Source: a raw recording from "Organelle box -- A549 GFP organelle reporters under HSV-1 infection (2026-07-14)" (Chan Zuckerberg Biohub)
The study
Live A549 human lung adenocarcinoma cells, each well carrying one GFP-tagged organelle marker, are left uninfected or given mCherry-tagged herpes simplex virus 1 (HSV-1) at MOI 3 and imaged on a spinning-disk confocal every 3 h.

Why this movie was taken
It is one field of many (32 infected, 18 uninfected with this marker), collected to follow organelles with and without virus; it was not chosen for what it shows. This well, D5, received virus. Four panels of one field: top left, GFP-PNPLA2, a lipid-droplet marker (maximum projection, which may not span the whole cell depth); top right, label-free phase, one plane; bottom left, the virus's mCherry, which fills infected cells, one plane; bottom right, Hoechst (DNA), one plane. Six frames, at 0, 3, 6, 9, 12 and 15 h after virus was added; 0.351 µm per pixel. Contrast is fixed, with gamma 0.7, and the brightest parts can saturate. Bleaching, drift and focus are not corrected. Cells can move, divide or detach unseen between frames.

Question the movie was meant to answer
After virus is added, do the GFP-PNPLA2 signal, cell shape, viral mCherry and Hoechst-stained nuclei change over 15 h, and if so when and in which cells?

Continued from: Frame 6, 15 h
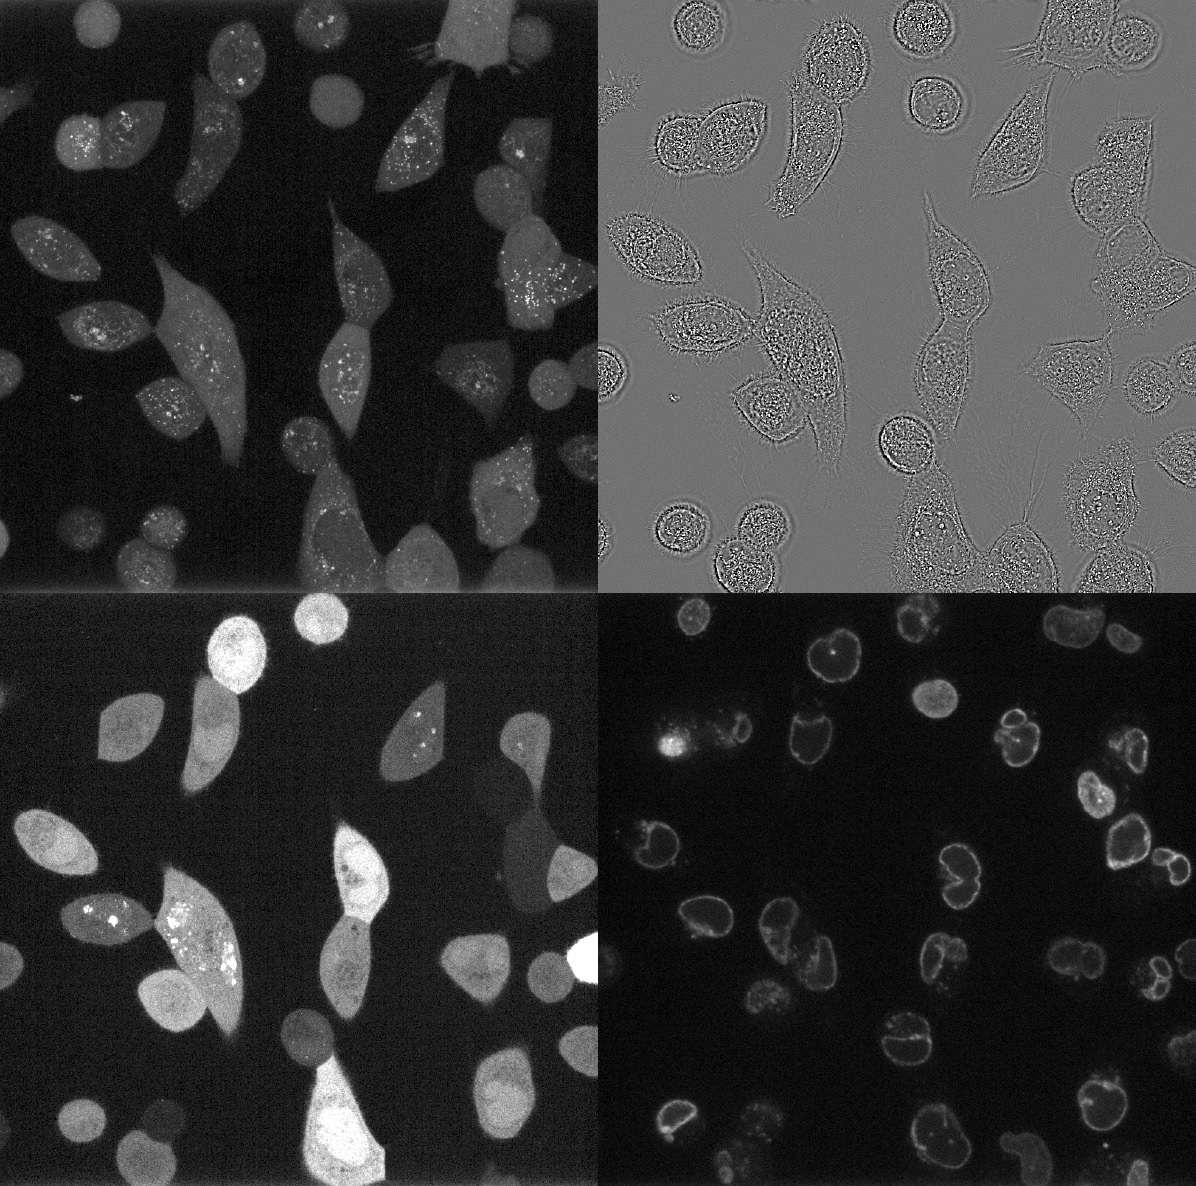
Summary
HSV-1 must deliver its genome to the nucleus and express its genes in sequence, and this movie shows how unevenly A549 cells pass through that programme. At 0 h no cell had detectable mCherry, PNPLA2 marked many puncta, and most cells were spread. By 3 h the cells had retracted and many had rounded, with mCherry barely detectable in only one; uninfected fields kept spreading. Viral mCherry appeared in about a third of cells by 6 h and over half by 9 h, then brightened through 12 and 15 h, leaving a minority negative. Positive cells increasingly had pale nuclei with a Hoechst-bright rim, some crossed by septa at 15 h. This is consistent with viral replication compartments displacing host chromatin, as described in other cells (PMC6832731), though no viral DNA or compartment marker was imaged. Two cells probably fused between 6 and 9 h. PNPLA2 puncta became fewer, formed chains in several positive cells at 12 h, and were mostly separate puncta or clusters by 15 h.

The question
The movie answers most of the question when set beside uninfected fields. Viral mCherry rises in different cells from 6 to 15 h. Rim-type nuclei increase from about a fifth at 3 h to about two thirds by 12 h, mainly in mCherry-positive cells once it is visible, and stay rare in two uninfected fields. Shape changes by 3 h: cell cover fell from about 67% to 31% of the field by 15 h, while it rose in the uninfected fields, so retraction goes with virus addition rather than imaging. Individual cells still round and re-elongate, so shape is a poor guide to a cell's stage. PNPLA2 puncta per cell fell by about 60%, mostly by 6 h, against about 10-25% without virus; the fall did not follow mCherry cell by cell, and crowding in rounded cells may exaggerate it. Diffuse PNPLA2 dimmed by about a fifth from 9 to 15 h, but held steady without virus. GFP position does not measure lipase activity.

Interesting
1. The three cells with the brightest Hoechst at 0 h were also the brightest in diffuse PNPLA2; two stayed negative and the third was only faintly positive at 15 h. A pre-existing cell state, or high PNPLA2, might delay infection. Another late negative cell had many puncta until 6 h and then lost them, so being diffuse is not always the starting state. Confidence is low to moderate, with few cells. Test by scoring 0 h GFP and Hoechst against mCherry onset across all fields, then varying PNPLA2 expression.

2. PNPLA2 chains at 12 h could be clustered droplets or enzyme on another membrane. Two uninfected fields lacked them at that hour. I am confident of the pattern, not its cause. Test with a neutral-lipid dye, ER and microtubule markers, and frequent imaging.

3. The large elongated cell probably arose by fusion: two mCherry-negative cells at 6 h were replaced at 9 h by one body with two nuclei and evenly mixed PNPLA2 and mCherry. It then gained many mCherry clusters by 15 h, perhaps aggregates or lysosomes. Confidence is moderate to high for fusion, high for clusters, low for their identity. Test with membrane labels, z-stacks, faster imaging and a lysosomal marker.

